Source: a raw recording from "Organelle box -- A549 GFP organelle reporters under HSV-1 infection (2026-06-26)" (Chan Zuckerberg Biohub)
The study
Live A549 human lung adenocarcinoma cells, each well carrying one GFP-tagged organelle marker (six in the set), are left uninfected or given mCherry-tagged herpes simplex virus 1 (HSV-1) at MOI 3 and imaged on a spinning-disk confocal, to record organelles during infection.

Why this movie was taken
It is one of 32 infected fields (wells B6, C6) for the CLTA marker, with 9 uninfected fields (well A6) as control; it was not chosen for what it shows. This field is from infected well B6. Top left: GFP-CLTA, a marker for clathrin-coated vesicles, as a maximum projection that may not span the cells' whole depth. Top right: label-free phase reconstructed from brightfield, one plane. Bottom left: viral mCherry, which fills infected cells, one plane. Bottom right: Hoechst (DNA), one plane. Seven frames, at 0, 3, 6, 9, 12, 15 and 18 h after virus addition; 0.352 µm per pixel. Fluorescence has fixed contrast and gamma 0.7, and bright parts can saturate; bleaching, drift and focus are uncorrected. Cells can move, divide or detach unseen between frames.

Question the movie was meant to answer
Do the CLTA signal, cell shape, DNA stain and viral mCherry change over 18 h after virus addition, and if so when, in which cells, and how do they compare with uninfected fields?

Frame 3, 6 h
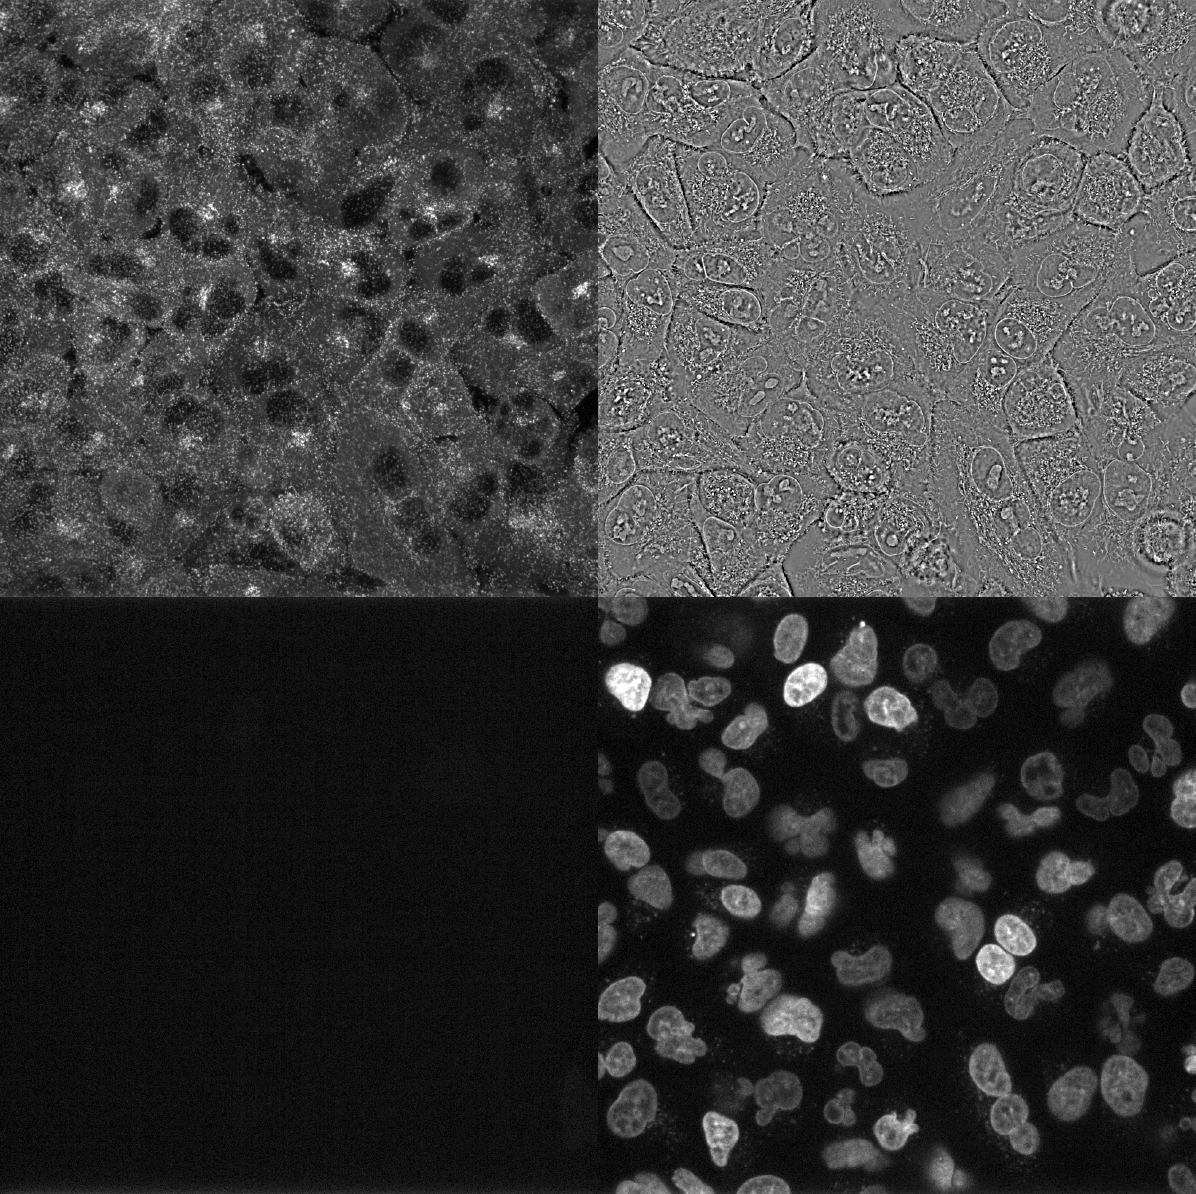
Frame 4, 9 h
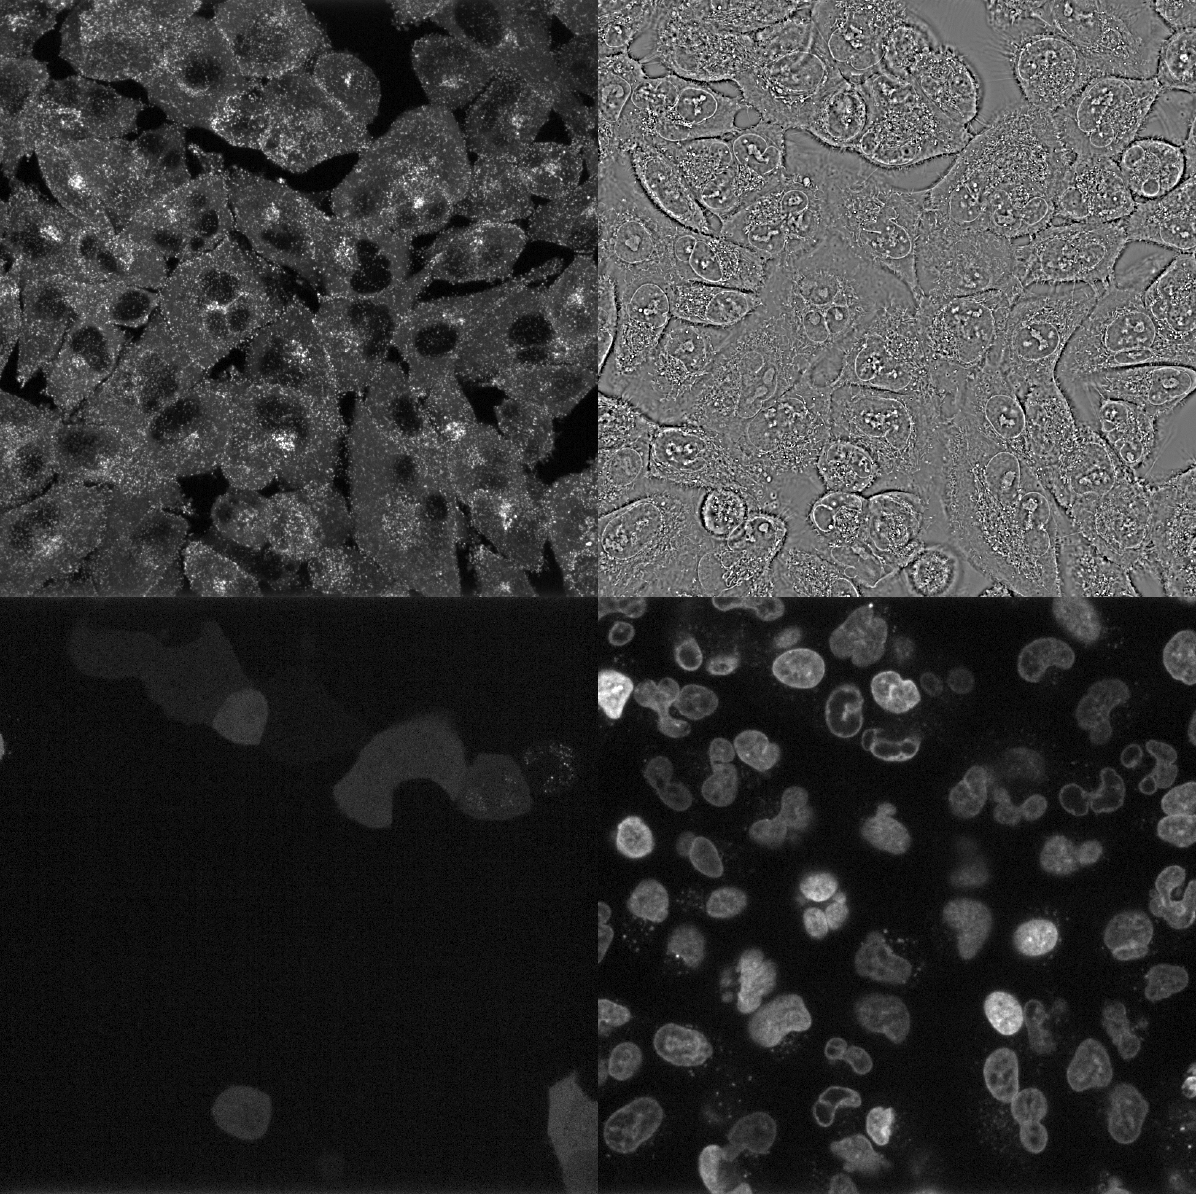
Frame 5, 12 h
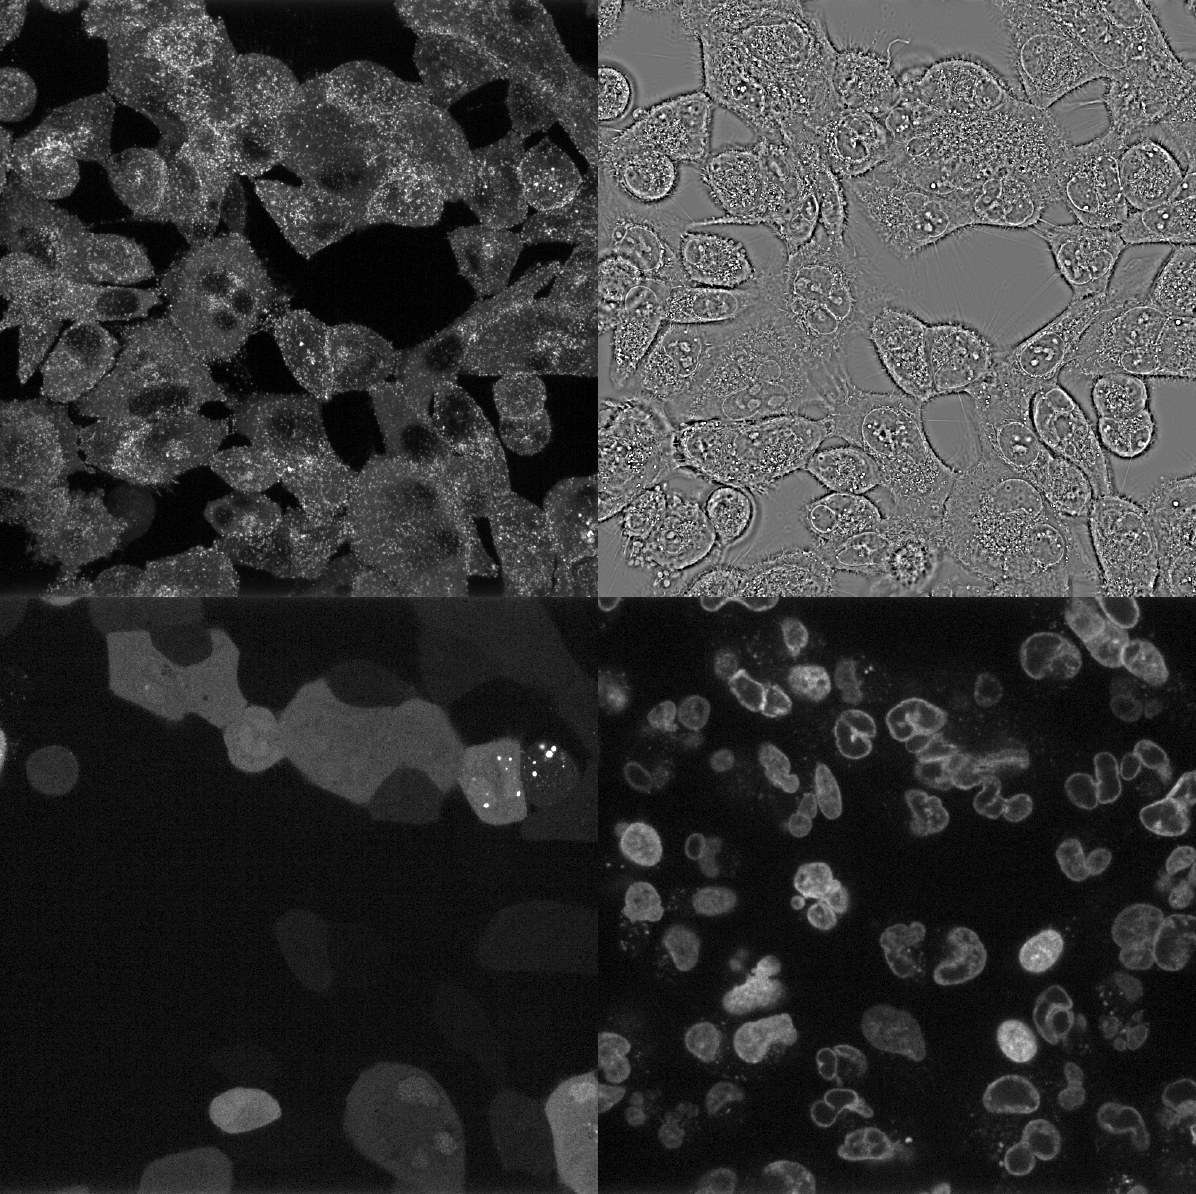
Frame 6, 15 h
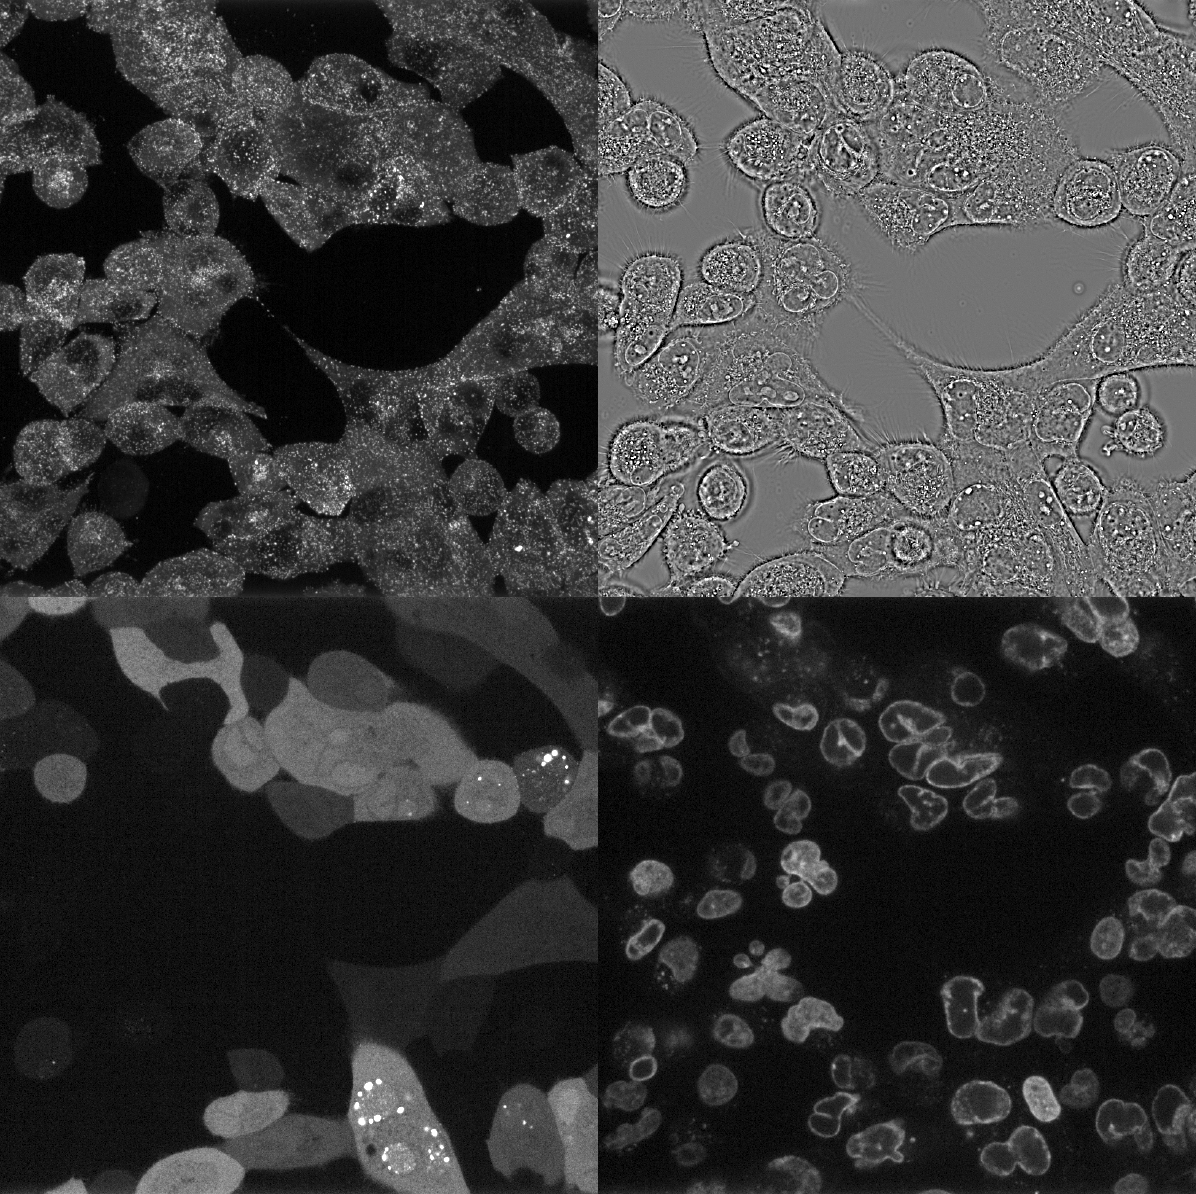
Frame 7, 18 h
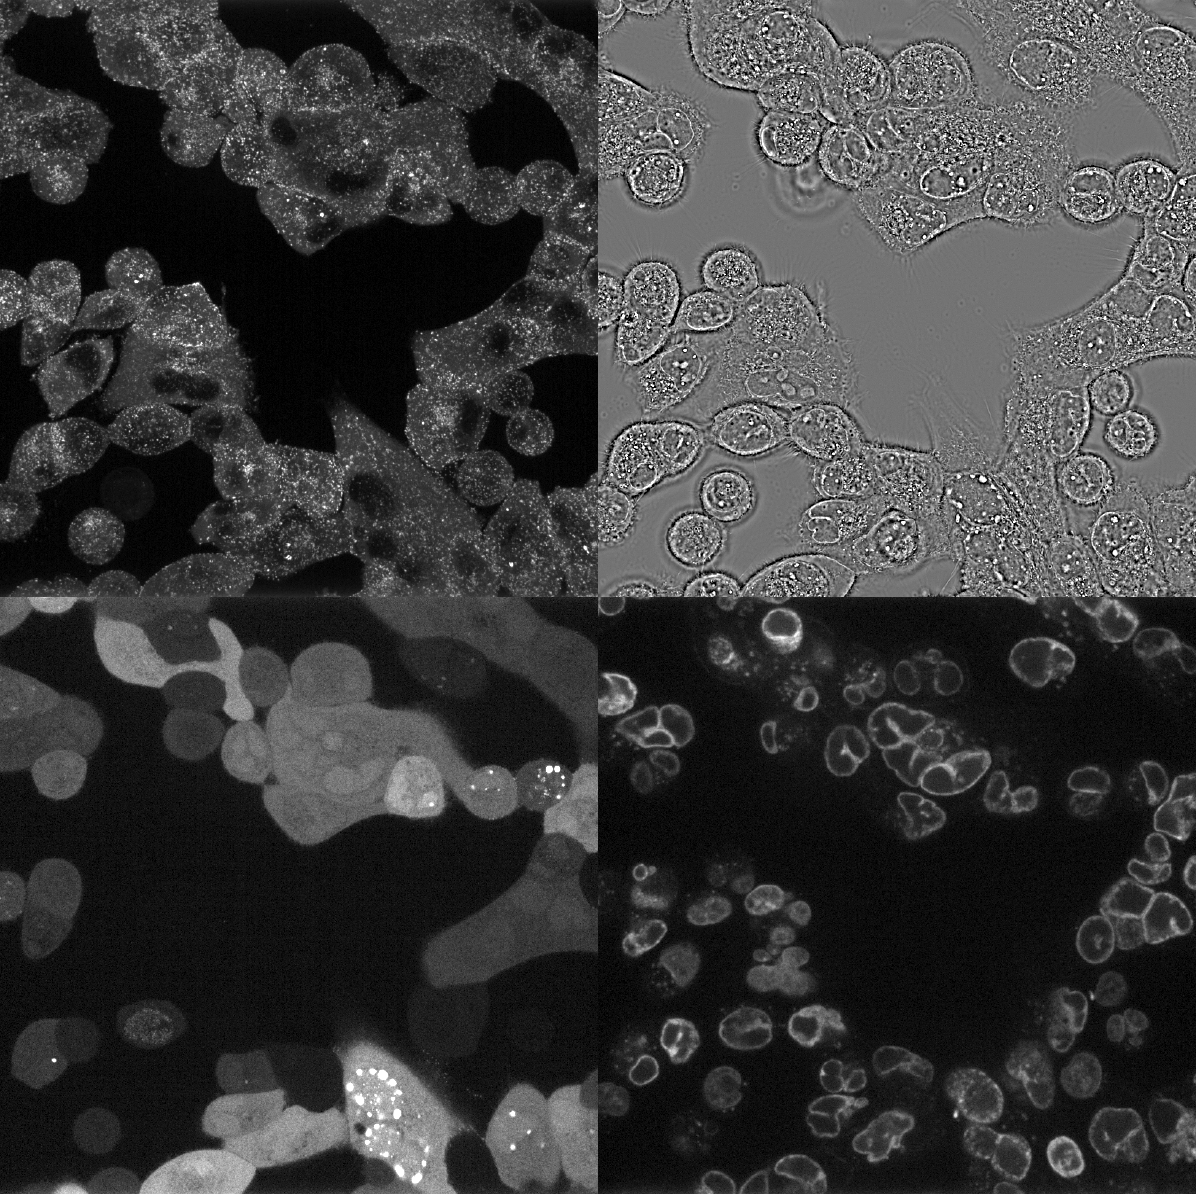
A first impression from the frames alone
Nuclear mCherry enrichment is followed by a crowd of micrometre-scale bodies at the nuclear rims. Seen: mCherry is concentrated over the rimmed nuclei at 12 h. Bright bodies appear along or over these nuclei at 15 h, become more numerous or larger at 18 h, and accompany dense phase granules, without matching CLTA structures. Few other cells show such a crowd. Inference: a tagged viral protein may accumulate in replication compartments and then collect in nuclear, nuclear-envelope or perinuclear aggregates. Lysosomes or autophagic bodies are less favoured but not excluded, since mCherry resists acid and degradation.

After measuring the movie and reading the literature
Infected nuclei fill with bright viral-reporter clumps
In one large herpes-infected cell with several nuclei, the red virus reporter first concentrates over the nuclei and, three hours later, about 20 bright clumps have appeared over the same nuclei, resembling nuclear protein clumps already described for viruses with fluorescently tagged capsid protein.

What cannot be tested comes first. mCherry and Hoechst are single planes, the mCherry construct is not named, and there are no capsid, ICP8, lamin or lysosome stains. Depth, composition and cause are therefore untested.

What is seen: in one large multinucleate cell at the lower edge, mCherry at 12 h is concentrated over the Hoechst-poor interior of the largest nucleus (1.6 times the surrounding cytoplasm) and more patchily over the touching pair (1.1 by median), with no compact bodies. At 15 h there are 20 bodies and at 18 h 28, many saturated, so their apparent 2 µm diameter is an upper estimate. Eighteen of 20, then 25 of 27, lie over nuclei that cover under half of the cell; displacing the nuclear outline weakens or removes this. 'At the rims' is not established: about 60% lie near the edge against about half of nuclear area. The bodies do not match CLTA. Only the largest match dense phase bodies, which also occur in a nucleus without mCherry bodies.

Bodies appear late in 4 of 4 infected fields from two wells and in 0 of 2 uninfected fields. At 18 h there are 9 clusters of five or more, a minority of the infected cells. Nuclear excess is seen in three of the four fields. In B_6_9 it is absent (21 of 43 in nuclei against 44% of area), so cytoplasmic puncta form part of the picture, and more than one kind of body may exist. Nuclear enrichment predicts bodies poorly, and in C_6_13 at 18 h not at all. The sequence from nuclear pool to bodies was followed in one cell, and does not show that one supplies the other.

The best reading for this cell is a late intranuclear aggregate of virus-encoded mCherry protein, about 0.6. The nearest paper opened, PMC3432071, describes similar nuclear aggregates of fluorescently tagged VP26, dense, dependent on tag and cell type, distinct from ICP8-labelled replication compartments and likened to assemblons. A capsid tag is thus a candidate (about 0.3), but the strong cytoplasmic signal argues for caution. Lysosomal mCherry over the nucleus remains possible (about 0.2), more so in B_6_9. Nuclear-envelope sacs, nucleoli and early VICE domains fit less well. Imaging artefact does not explain the bodies, although saturation affects their size and one plane affects their apparent position.

What remains new is small: a 3-hourly live A549 example of a known kind of structure, perhaps induced by the tag. The construct's identity and a z-stack would decide most of it, followed by VP5, ICP8 and LAMP1 staining.

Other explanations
1. Lysosomal or autophagic mCherry above, below or beside nuclei (about 0.2 for the target cell, higher for B_6_9). For: no nuclear excess in B_6_9 (21 of 43) and cytoplasmic puncta there; mCherry is known to resist lysosomal breakdown (established; PMC3931630 seen as abstract only). Against in the target: 18 of 20 and 25 of 27 over nuclei. Untested: LAMP1, z.
2. Nuclear-envelope or perinuclear-space accumulations (about 0.08). For: many touch the rim. Against: 60% near edge v 50% of area.
3. Displaced nucleoli or host condensates taking up mCherry (about 0.1). For: dense phase bodies occur without mCherry. Against: 20-28 bodies over about three nuclei exceeds usual nucleolar number (inference).
4. Replication compartments. They fit the diffuse 12 h zones; the later bodies are compact. ICP8 was not in VP26 aggregates.
5. VICE domains: form at 2-3 h and do not change much once formed; these bodies appear after 12 h.
6. Artefact: unlikely. Bleed-through from GFP or Hoechst is not supported; noise gives 0 blobs in 14 uninfected frames. Saturation inflates size only.

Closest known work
Nearest, opened: PMC3432071, VP26 tagging. Same: HSV-1, fluorescent tag, several large nuclear aggregates of amorphous electron-dense material, varying with tag, cell type and time; likened to assemblons prominent at 16 h; a HSV1(F) mRFP-VP26 strain cited as aggregating late. Differs: Vero, HeLa, RPE and neurons, known capsid tag, mostly fixed and GFP. It reports no such aggregates by VP5/VP26 immunolabel to 15 h in untagged 17+, though later ones are mentioned.
Left as new here: only an A549 live example, 3-hourly, with nuclear reporter enrichment one frame before the bodies, in 1 cell.
PMC2752995 (opened): VICE domains; same, nuclear foci of misfolded protein; differs, early and stable.
PMC6681629 (opened): homogeneous protein deposits in nuclei and cytoplasm of Us3-deleted virus by EM; differs, mutant and no time course.
PMC8123221 (not opened): ICP4 condensates and replication compartments.
PMC2913958 (not opened): VP26 mutant virus, capsid aggregation in the nucleus.

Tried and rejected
Results against the reading: B_6_9 bodies have no nuclear excess at 12, 15 or 18 h (12 of 29, 19 of 38, 21 of 43). Rim preference small. Phase match over all fields weak (mean rank 0.43-0.74). Enrichment is a poor predictor: with at least one body, enriched nuclei at 18 h were 4 of 12, 5 of 16, 5 of 16 and 3 of 8; non-enriched 2 of 13, 1 of 10, 0 of 12 and 7 of 18 (main, B_6_9, C_6_15, C_6_13), so C_6_13 goes slightly the other way. These nuclei are counted again at each time and some overlap other cells, so no p-value.
Rejected methods: shift-based registration, confounded by nuclear position, replaced by depth-matched ranks; the automatic 18 h cell mask in a check included neighbours, replaced by a hand polygon. Runs 7 and 21 gave no result and were redone as 13 and 24.
Fixed contrast, saturation and one focal plane of mCherry limit size, brightness and depth. Only GFP is projected, so the lack of CLTA match compares a projection with one plane.

